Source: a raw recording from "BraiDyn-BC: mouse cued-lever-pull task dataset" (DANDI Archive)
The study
25 water-restricted, head-fixed mice were imaged over 15 sessions while learning to pull a lever with the right forelimb within 1 s of a tone and hold it for water. The collection was made to relate cortex-wide activity to movement and to behavioural change during learning.

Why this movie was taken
It is one excerpt of many, from training day 4, not chosen for its content. Female VGluT1-Cre::Ai162 mouse, 95 days old, awake; GCaMP6s in excitatory neurons reports population calcium, not single cells. Dorsal cortex through intact skull; olfactory bulbs top, visual cortex bottom, left hemisphere left. Left panel: blue-excited fluorescence, fixed contrast. Right panel: blue minus violet dF/F against each pixel's 25th percentile in the clip, -8.0% (black) to +30.9% (white); some blood-flow signal remains on vessels. 199 frames, each averaging 9 raw frames (about 0.3 s), 0 to 59.4 s; no spatial scale. Tones (0.2 s): 3.8 and 16.7 s (pulls too short, no water), 42.2 s (successful; water 42.4 s). Lever-pull bouts also occur between tones, e.g. 9.1-12.6, 24.9-26.4, 51.7-53.9 s; licks mainly 42.2-44.8 s. Load-sensor movement is highest in the 2 s bins from 10 and 44 s.

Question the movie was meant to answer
Does activity across dorsal cortex change around tones, pulls, licks, water or body movement, and if so where and when?

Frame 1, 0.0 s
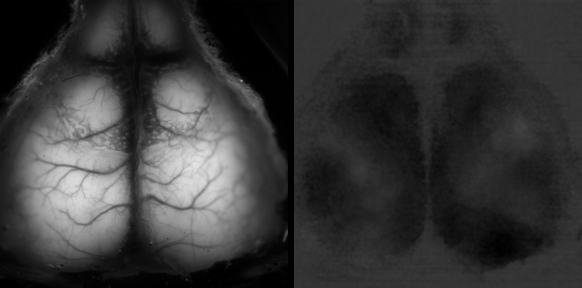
The excitatory neurons of the mouse's dorsal cortex are in a low-activity state as the clip opens, more than 3 s before the first tone. These glutamatergic cells carry GCaMP6s, whose fluorescence rises when spiking and synaptic input let calcium in and decays over roughly a second, so each pixel pools many cell bodies and their processes, weighted toward the upper layers. Through the intact skull both hemispheres are visible, from frontal motor cortex through somatosensory to visual cortex, with the olfactory bulbs in front and vessels absorbing light along the midline and across the surface.

These areas are wired together through corticocortical, callosal and thalamic loops. Pulling with the right forelimb should engage left motor and somatosensory cortex especially, but tone, licking, reward and arousal can each recruit much wider, bilateral territory; the experiment asks which do so.

Now, frontal and medial cortex on both sides lies below its own quiet reference level, as do left lateral cortex and, most deeply, right posterior, probably visual, cortex. A band through right, and more weakly left, somatosensory-parietal cortex sits nearer baseline. The hemispheres are therefore not perfectly matched, perhaps through ongoing spontaneous activity, though imperfect blood-flow correction could contribute. One frame cannot show whether the animal is still.

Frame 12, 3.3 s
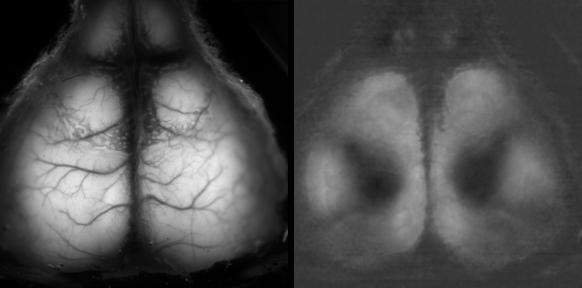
Excitatory networks in both hemispheres switch from the quiet opening state into a widespread, patterned activation before the tone at 3.8 s, so the tone cannot have caused it. Neurons of left medial frontal cortex, left lateral cortex and midline retrosplenial cortex, left more than right, rise first at about 1.2 s. Both frontal cortices follow by 1.8 s, fade somewhat, then climb strongly by 3.3 s together with the whole midline strip and lateral cortex on each side. Central somatosensory-parietal cortex, the area nearest baseline at the start, instead falls and stays low, while right visual cortex recovers from its deep trough.

The near mirror symmetry suggests callosal or shared thalamic and neuromodulatory drive. The load sensor stays at about 0.3 of its session average through these seconds and the only recorded lever contact is at 0.2 s, so gross body movement is an unlikely cause; an arousal shift, preparation or whisking, which the sensor may not register, remains possible. The fading of the early left-right mismatch favours ongoing activity over a fixed optical cause.

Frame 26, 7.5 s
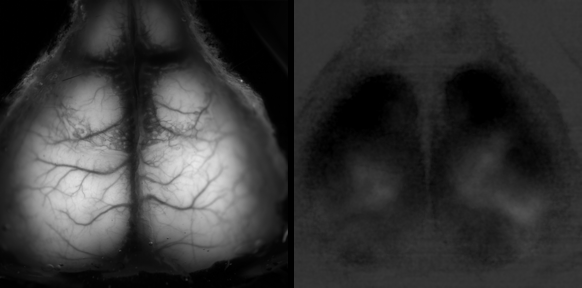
Excitatory activity moves from frontal-midline networks to somatosensory cortex as the failed pull bout (4.1-6.2 s) and brief licking (4.1-4.6 s) follow the 3.8 s tone. Frontal and lateral cortex are still elevated at 3.9 s, with left lateral cortex strongest, but that area was rising before the tone, so it is not clearly an auditory response. At 4.2 s, with pull onset, the suppressed central areas and posterior cortex fill in on both sides. By 4.8 s central somatosensory neurons are the most active, in oblique bands across probable limb areas, while medial frontal cortex, already falling since 3.6 s, reaches baseline by 5.7 s. Limb, tongue and postural feedback fit this timing, and the bilateral pattern suggests wider movement than right-forelimb drive alone; tone-evoked arousal could contribute.

The olfactory bulbs rise from 4.2 s and stay active to about 6.6 s, perhaps with sniffing. Somatosensory bands persist as long, and visual and posterolateral cortex brighten briefly at 6.3-6.6 s, just after pulling stops.

By 7.5 s frontal cortex is far below baseline and only weak somatosensory-parietal activity remains. This probably reflects network quieting plus GCaMP6s decay; residual blood-flow signal may deepen the trough.

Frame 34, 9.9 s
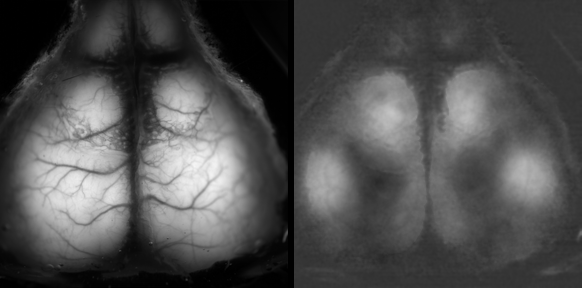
Excitatory networks fall into a cortex-wide trough, then re-enter the frontal-lateral-midline mode seen before the first tone, this time as an untoned lever-pull bout begins. At 7.8 s the remaining somatosensory activity has gone and both hemispheres lie well below baseline. By 8.4 s frontal and lateral cortex rebound together, about 0.7 s before the pulls start at 9.1 s. They dip at 8.7 s, then grow steeply through 9.9 s, joined by midline retrosplenial cortex.

The early rise could reflect preparation, arousal or whisking. The later growth accompanies the first pulls, yet body movement averages only 0.2 of its session mean from 8 to 10 s, so it does not need vigorous movement. The lateral patches are probably whisker or face somatosensory cortex. Central somatosensory cortex, probably including limb areas, stays comparatively low although the lever is already being pulled. The near bilateral match again argues against right-forelimb drive alone.

Because the same pattern appears without a tone, it is more likely a recurring behavioural or internal state than a sound response.

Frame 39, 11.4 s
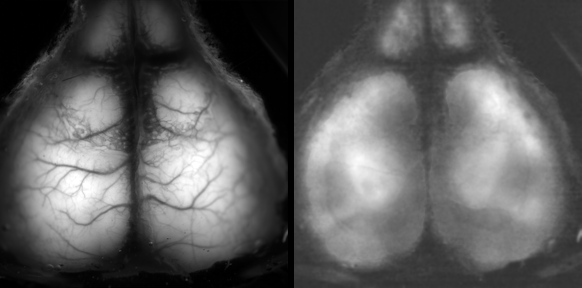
Excitatory activity passes from the frontal-lateral mode into somatosensory cortex, repeating the sequence around the first tone, now with no sound. Within 0.3 s, by 10.2 s, as licks are recorded (10.0-10.5 s), the gaps fill in and posterior cortex rises on both sides. Central somatosensory populations, probably limb and trunk areas, then ignite at 10.5-10.8 s and persist, strongest on the left, as medial frontal cortex fades. By 11.4 s the anterolateral frontal rims are highly active, while the lateral patches that led at 9.9 s lie below their surroundings.

This falls about 1 s into the pull bout, in a 2 s bin with more than twice the session's average body movement, so limb, tongue and postural feedback plus movement-related arousal probably drive it. The left bias fits right-forelimb use, but the bilateral spread suggests whole-body movement. The olfactory bulbs rise again, perhaps with sniffing.

The brief midline and vein-edge signal at 10.2-10.5 s coincides with the licks and is more likely brain motion or blood volume than neuronal calcium.

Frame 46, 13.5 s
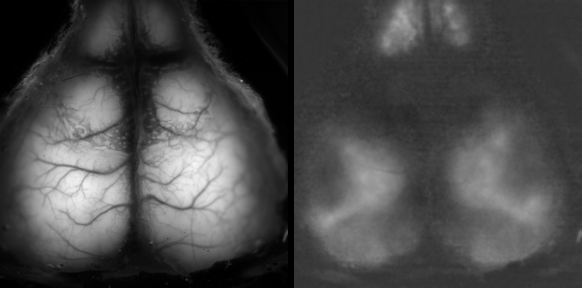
Excitatory activity peaks, then drains from front to back as the pull bout ends, leaving somatosensory-parietal cortex as the most active territory. Anterolateral frontal cortex on both sides, probably including forelimb and orofacial motor areas, surges at 11.7 s, when a lick is recorded, and fades steadily after 12.0 s, before pulling stops at 12.6 s. Central somatosensory populations stay strong through 12.9 s, left most intense, while posterolateral foci beside visual cortex strengthen on both sides and visual cortex itself peaks at about 12.6 s. Probable whisker cortex remains a low island enclosed by this active band.

The order fits motor drive ending before limb and postural feedback, though slow GCaMP6s decay may prolong the somatosensory phase. Between 13.2 and 13.5 s the whole cortex drops together, returning frontal areas to about baseline or below. So abrupt and shared a fall suggests withdrawal of common arousal or movement-related input, perhaps accentuated by residual blood-flow signal.

The olfactory bulbs reach their peak at 13.2 s as cortex falls, so they lag it; continued sniffing is possible.

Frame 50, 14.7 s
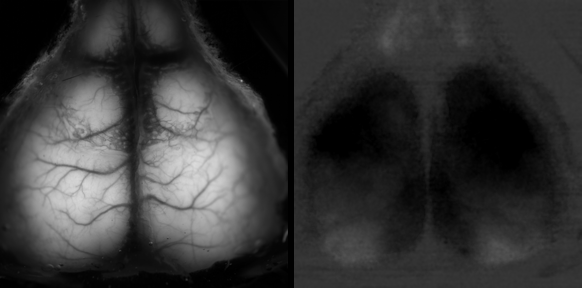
Excitatory populations continue shutting down about 2 s after the pull bout, and visual cortex is the last area to stay active. Frontal and midline retrosplenial cortex fall below baseline at 13.8 s while central somatosensory cortex is still fading. Anterolateral frontal and left lateral cortex recover briefly at 14.1 s, then sink again. By 14.4 s posterior, probably visual, cortex stands out on both sides. At 14.7 s it too is weak, and frontal and lateral cortex are in a deep bilateral trough.

No tone occurs here and body movement is low from 14 s, so loss of movement-related and arousal drive is the likeliest cause. Visual neurons brightening relative to 14.1 s suggests a separate input rather than slow GCaMP6s decay alone. Imperfectly corrected blood volume, which lags activity, could deepen the trough, most of all in frontal cortex.

The olfactory bulbs now fade as well, consistent with sniffing subsiding, though breathing is not visible.

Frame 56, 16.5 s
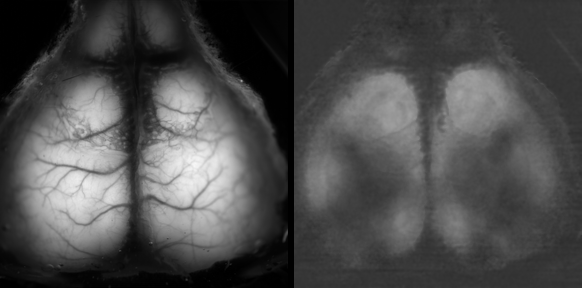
Excitatory networks climb out of the trough and rebuild the frontal-lateral-midline mode, for the third time in this clip and again ahead of a tone. Both hemispheres recover to near baseline by 15.0 s. Visual cortex then brightens on both sides at 15.3 s and is lost by 15.6 s, so its late activity was intermittent rather than a lingering tail.

As somatosensory and visual cortex sink, anterolateral frontal populations and paired retrosplenial foci stand out by 15.9 s. All of frontal cortex surges at 16.2 s, and the lateral, probably whisker or face, patches join at 16.5 s, left strongest, while central somatosensory cortex stays low.

The surge precedes the 16.7 s tone, so sound did not start it. Preparation, an arousal shift or whisking could, and expectation of a tone is only a guess. The olfactory bulbs fade to baseline meanwhile, so this mode does not require raised bulb activity.

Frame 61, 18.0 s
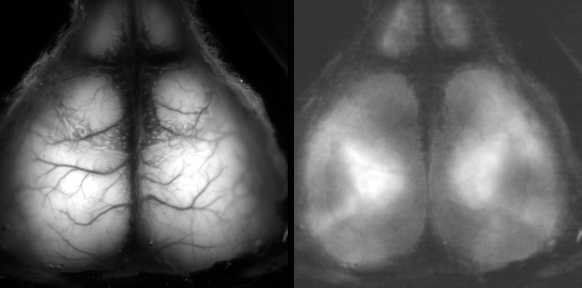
Excitatory activity passes from the frontal-lateral mode into somatosensory cortex for the third time, now around the 16.7 s tone, its failed, too-short pull (bout 16.8-17.6 s) and licks (16.9-17.3 s). By 16.8 s frontal activity has begun to ebb while retrosplenial, posterior and the previously suppressed areas climb, leaving activity almost uniform at 17.1 s. Central somatosensory populations then ignite on both sides by 17.4 s, together with a left posterolateral focus, and intensify through 18.0 s, left strongest, while medial frontal cortex falls.

No distinct auditory response appears at the visible lateral edge. The 0.3-0.6 s delay from pull onset and the match to the untoned bout favour limb, tongue and postural feedback plus movement-related arousal. The pull starts only about 0.1 s after the tone, sooner than a likely reaction, so the movement may already have been under way. The left bias fits right-forelimb use. Probable whisker cortex again remains a low island.

The vein-edge signal at 17.1-17.4 s recurs with the licks, consistent with movement-linked brain motion or blood volume. The olfactory bulbs rise only from 17.7 s, after somatosensory ignition, perhaps with sniffing.

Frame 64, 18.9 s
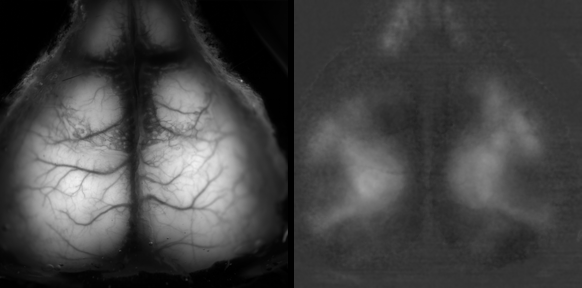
Excitatory populations shut down across both hemispheres about 2 s after the tone and 1 s after the pull ends, closing the third frontal-to-somatosensory sequence. Through 18.3 s central somatosensory cortex and right anterolateral cortex, probably orofacial or forelimb sensorimotor territory, hold their activity, while medial frontal and retrosplenial neurons are already fading. The whole cortex then drops together by 18.6 s and further by 18.9 s, leaving somatosensory cortex (left strongest), its posterolateral extensions and the anterolateral strips above baseline. Medial frontal and right posterior, probably visual, cortex slip to or slightly below it.

This resembles the collapse at 13.2-13.5 s, so loss of shared movement-related or arousal drive is again likely. The surviving pattern probably combines lingering limb and face feedback with slow GCaMP6s decay from the most active cells. The uniform part of the fall is fast for this indicator, so residual blood-flow signal may add to it.

The olfactory bulbs now fade alongside cortex, unlike after the untoned bout, when they outlasted its fall.

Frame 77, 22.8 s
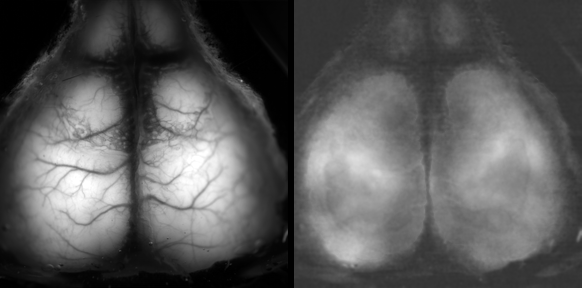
Excitatory networks finish shutting down, rebuild a frontal-lateral state and tip into a fourth frontal-to-somatosensory sequence as an untoned lever-pull bout (22.3-23.3 s) and licks (22.3-22.7 s) begin. A single lever contact at 19.0 s barely interrupts the decline: residual somatosensory and anterolateral activity fades by 19.5 s, and both hemispheres reach a deep trough at 20.1 s.

Frontal and left lateral populations recover first, by 20.7 s, more than 1 s before the pulls. Visual and retrosplenial cortex join by 21.6 s, leaving central somatosensory cortex as a low island. That gap fills at 22.2-22.5 s with pull onset, when a left posterior, probably visual, focus is strongest. By 22.8 s somatosensory cortex dominates on both sides, left more, and the olfactory bulbs rise from below baseline.

The sequence therefore needs no tone but does accompany pulling, licking and raised body movement, which fits preparation or arousal followed by movement and sensory feedback. The left visual focus is new; one-sided visual input or spontaneous activity could explain it. Midline-edge signal during the licks again hints at brain motion or blood volume.

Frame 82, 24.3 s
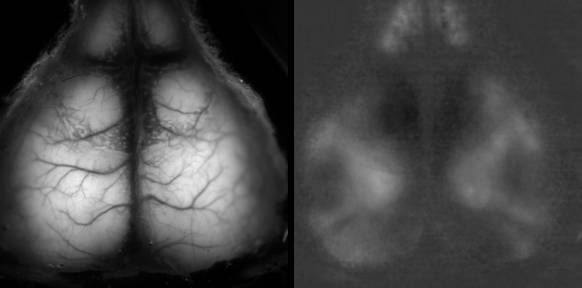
Excitatory activity concentrates in somatosensory cortex during the last of the 22.3-23.3 s pull bout, then fades once pulling stops while the olfactory bulbs become active. Left central somatosensory populations peak at 23.1-23.4 s, and their strongest activity moves from the anterolateral part of the band to a posteromedial core. On the usual mouse body map this runs from forelimb toward hindlimb and trunk, so postural or whole-body feedback probably joins forelimb use. The right core matches it more weakly, as right-forelimb pulling would favour.

Medial frontal neurons fade from the start and sink below baseline, left most deeply, by 24.3 s, while the right anterolateral strip outlasts its left counterpart. Probable whisker cortex stays low within the surviving ring. The left posterior bias fades gradually, still visible at 23.7 s, so it outlasts the bout rather than being a momentary event.

The olfactory bulbs strengthen to 23.7 s and ebb more slowly than cortex. Their patchy signal, perhaps from glomerular or mitral and tufted cell activity, fits odour sampling or sniffing that follows movement with a delay.

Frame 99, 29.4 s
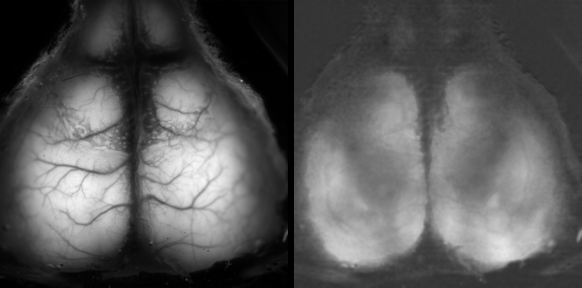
Excitatory networks give only a small response to a lever-pull bout (24.9-26.4 s), fall quiet within it, then rebuild a midline-frontal mode that grows into broad activation of visual and lateral cortex with no tone and no recorded pull from 26.4 s to 29.4 s. At 25.2-25.5 s, just after pulling starts, medial frontal cortex recovers slightly and both limb somatosensory cores brighten modestly, followed by a brief right lateral flash at 25.8 s. By 26.1 s, still within the bout, most cortex is below baseline. Body movement is below average and no licks are recorded here, so the size of the cortical sequence probably depends on how vigorously the animal moves.

Frontal cortex leads the recovery at 26.7-27.6 s while limb somatosensory cortex sinks, and a right posterior focus appears. Frontal, midline and retrosplenial populations strengthen by 28.5 s. By 29.4 s visual and probable whisker cortex are intensely active on both sides, with limb areas lagging. Body movement stays low, at 0.4 of its average from 28 s, so whisking, visual input, preparation or an arousal surge are likelier causes than gross movement.

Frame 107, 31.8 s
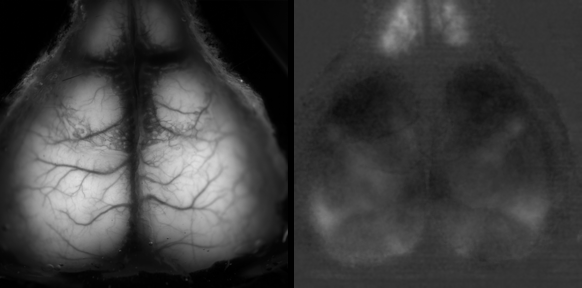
Excitatory networks complete a fifth sweep into somatosensory cortex and then shut down, around an untoned pull bout (29.6-30.3 s) with licks (29.7-30.1 s). By 29.7 s almost all dorsal cortex is active, and visual cortex, right strongest, is the peak; this visual surge, begun before the pulls, sets the sweep apart from previous ones. Limb and trunk somatosensory populations ignite at 30.0-30.3 s and by 30.6 s match visual cortex, left slightly most intense, as visual and medial frontal activity declines. The rise within about half a second of pull onset fits limb and postural feedback; the left lead fits right-forelimb use but is small, so most of the drive is bilateral.

Activity drops broadly by 30.9 s, soon after pulling ends. Anterolateral frontal cortex slips below baseline by 31.5 s and is lowest at 31.8 s, while paired posterolateral foci, possibly auditory or lateral visual cortex, outlast the limb areas.

The olfactory bulbs rise from 30.6 s and stay high through the cortical collapse, so they lag cortex, perhaps with sniffing; their rise also argues against a field-wide illumination change.

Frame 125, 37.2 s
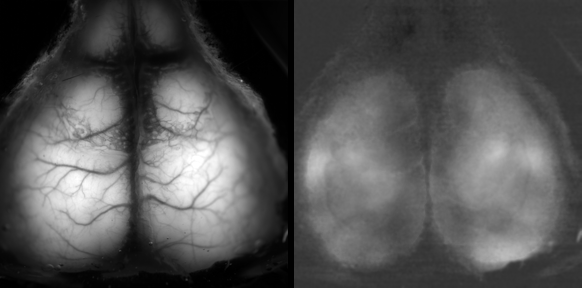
Excitatory networks now alternate between cortex-wide silence and activation about every 2 s, and each activation follows a short untoned lever-pull bout (32.6-33.3, 34.8-35.4 and 36.7-37.1 s). A deep trough at 32.4-32.7 s, frontal and anterolateral cortex lowest, gives way by 33.6 s to strong bilateral limb-trunk somatosensory activity. By 34.5 s frontal cortex is below baseline again, leaving somatosensory and posterolateral remnants. A weaker somatosensory rebound at 35.4 s and another trough at 36.3 s follow.

By 37.2 s activation is broad: far-lateral, probably face or whisker, populations join limb areas, and right visual cortex, already rising before the pull, is intense while medial frontal cortex lags. No frontal build-up precedes these bouts, so the frontal-lateral mode is not required for pulling. The two stronger bursts include licks and the weaker one does not, which suggests that orofacial movement or overall vigour adds to limb feedback. Right-forelimb pulls here give symmetric or right-leaning activity, so left dominance is not a fixed feature.

Residual blood-flow signal may deepen the troughs. The olfactory bulbs stay weakly active after the first two bouts and are near baseline by 37.2 s.

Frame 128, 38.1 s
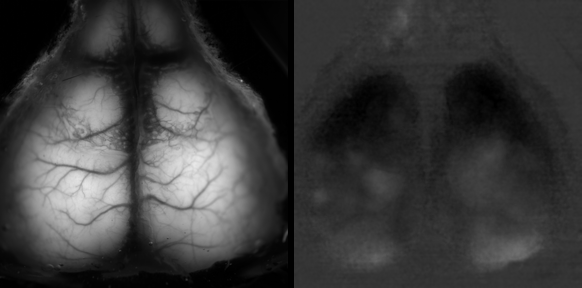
Excitatory networks shut down again from front to back within about 1 s, as the brief pull bout ends at 37.1 s, extending the on-off alternation. Medial frontal and midline neurons drop out first, by 37.5 s, while limb-trunk somatosensory populations stay active, right strongest, and far-lateral, probably face or whisker, activity weakens. By 37.8 s anterolateral activity has gone too. At 38.1 s frontal and anterolateral cortex plunge far below baseline on both sides, leaving faint somatosensory cores and visual cortex, right stronger, as the most active area.

The persistent visual activity resembles the end of the 9.1-12.6 s bout, so posterior cortex probably has an input or decay time partly independent of frontal drive. Loss of movement-related and arousal drive after pulling could explain the sequence; the last frontal plunge may be deepened by residual blood-flow signal.

The olfactory bulbs recover slightly from their dip by 37.5 s, and the left keeps faint patchy activity as cortex falls, perhaps with sniffing.

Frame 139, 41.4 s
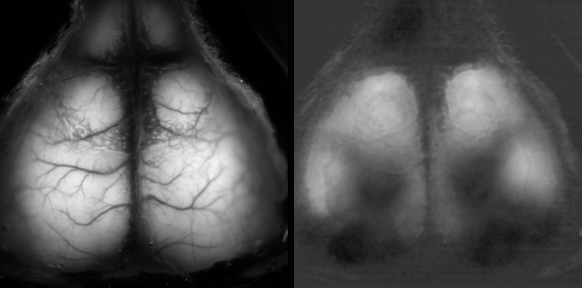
Excitatory networks rebuild the frontal-lateral-midline mode after one more brief burst, again before a tone (42.2 s). The burst starts with a single lever contact at 38.3 s: medial frontal and far-lateral foci appear at 38.4 s, and by 38.7 s frontal, limb somatosensory and far-lateral populations are active together on both sides. Activity is near baseline by 39.3 s and below it at 39.6 s. At 40.2 s the trough is deepest in visual and central somatosensory cortex, whereas at 38.1 s it was deepest frontally, so these silences are not one uniform event.

Anterolateral frontal neurons recover first, from 39.9 s, while posterior cortex is still sinking. All of frontal cortex follows by 40.8 s, and by 41.4 s lateral, probably whisker or face, and retrosplenial populations join strongly, with limb and visual areas still low. No pull is recorded after 38.3 s and body movement from 40 s is about a tenth of average, so this build-up precedes gross movement and could reflect preparation, anticipation or arousal. All three tones follow this mode, but it also arises without them.

The left olfactory bulb falls below baseline as frontal cortex rises, perhaps as sniffing subsides.

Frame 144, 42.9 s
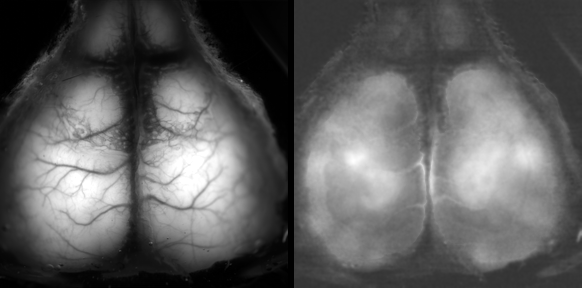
Excitatory activity passes from the frontal-lateral mode into somatosensory cortex again, now as the tone (42.2 s), successful pull, water (42.4 s) and first licks come together. Frontal and lateral populations stay high through 42.0 s while visual cortex climbs out of its trough, so that recovery precedes the sound. By 42.3 s the central gaps fill on both sides. Limb-trunk somatosensory cores then emerge at 42.6 s and intensify by 42.9 s as medial frontal neurons fade, despite water delivery.

A sharp left focus, anterolateral to the core and probably forelimb or face cortex, ignites at 42.9 s; the right core is broader, with a separate lateral focus. Forelimb, tongue and jaw feedback could all contribute, and their overlap prevents separation. So far the order resembles the failed trials, with no clear reward-specific response.

The midline vein-edge signal is especially strong at 42.6 s, again suggesting brain motion or blood-volume change. The olfactory bulbs recover slightly, perhaps with sniffing.

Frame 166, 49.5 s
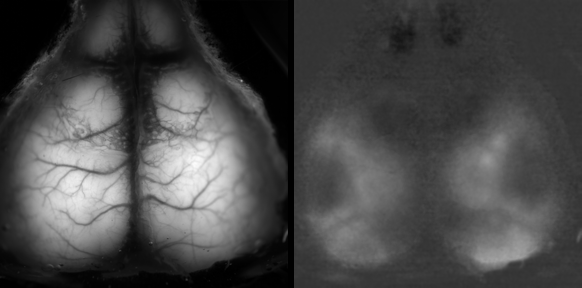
Limb-trunk somatosensory cortex holds the longest activation of the clip, about 7 s, spanning the rewarded pulls (to 44.4 s), most of the licking (to 44.8 s) and a second, untoned pull bout (47.0-48.8 s). Both cores are intense from 43.2 s and remain active through 48.9 s, joined at first by posterolateral foci, right most extensive. The anterolateral, probably forelimb, part of the band sinks by 46.5 s, then both sides brighten again by 48.3 s within the second bout, so renewed limb feedback explains the late phase better than slow GCaMP6s decay. Body movement, 2.3 times average from 44 s and still above average to 50 s, probably carries the interval between, although reward-related arousal may add; one rewarded trial cannot separate these.

Anterolateral frontal populations sink while licking continues, from 42.6 s to 44.4 s, then partly recover. The olfactory bulbs surge at 43.8-45.9 s and fade from 46.2 s, perhaps with sniffing around the water.

By 49.5 s frontal cortex is at baseline and the bulbs below it, leaving somatosensory remnants and visual cortex, right strongest. Visual activity outlasting the shutdown recalls 14.4 and 38.1 s.

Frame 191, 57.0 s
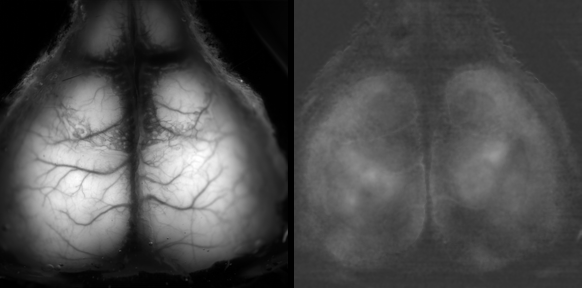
Excitatory networks run the frontal-to-somatosensory sequence again around the untoned 51.7-53.9 s pull bout, but the build-up starts differently. At 50.1-50.7 s medial frontal neurons, left stronger, become active nearly alone while anterolateral and lateral cortex are suppressed, so anterolateral frontal cortex does not always lead, as it did at 39.9 s. Medial premotor preparation is possible, though spontaneous activity could do the same.

By 51.9 s, just after pulling and licking start, nearly all cortex is active, frontal most; bright vein edges suggest added brain motion or blood-volume signal. Limb-trunk somatosensory cores peak at 52.2-53.1 s and dominate on both sides by 53.4 s, ringing probable whisker cortex on the right, and the olfactory bulbs surge, perhaps with sniffing.

After pulling ends, activity falls to a low at 54.9 s. A further pull bout (55.0-57.5 s, with a lick at 55.1 s) brings only a modest somatosensory rebound at 55.2-55.5 s. Visual cortex re-emerges by 55.8 s, favouring renewed input over slow GCaMP6s decay, but frontal cortex reaches another trough at 56.4 s while pulling is still recorded. By 57.0 s frontal rims, lateral cortex and limb cores reactivate moderately. Body movement is below average, so weak or partial pulls probably recruit cortex less.

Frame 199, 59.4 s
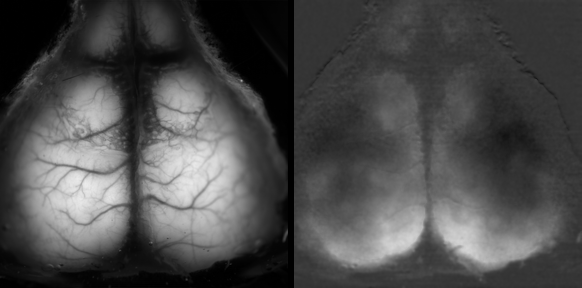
Excitatory activity passes from limb somatosensory cortex to visual and retrosplenial cortex as the last pull bout ends at 57.5 s, with no tone and no recorded pull or lick afterwards. Limb-trunk cores and anterolateral strips strengthen at 57.3-57.6 s as medial frontal neurons fade. By 58.2 s only the cores and weak posterolateral foci remain, with frontal and lateral cortex below baseline. The olfactory bulbs rise weakly from 57.3 s and persist to 58.2 s, perhaps with sniffing, so they lag the cortical reactivation.

As the cores fade at 58.5 s, medial posterior cortex rises on both sides. Visual and retrosplenial populations become intense by 59.4 s while lateral cortex lies in a trough, deepest on the right at 59.1 s. Body movement is about 0.2 of its average in these last 2 s. Growth from near baseline rules out slow GCaMP6s decay and favours new visual input, eye movement or an internal state change over gross movement. Fine signal along the tissue border suggests slight motion, but cannot explain this broad rise.

Medial frontal neurons, left stronger, recover at 59.4 s without anterolateral cortex, resembling 50.7 s; the clip ends before showing whether another sequence follows.

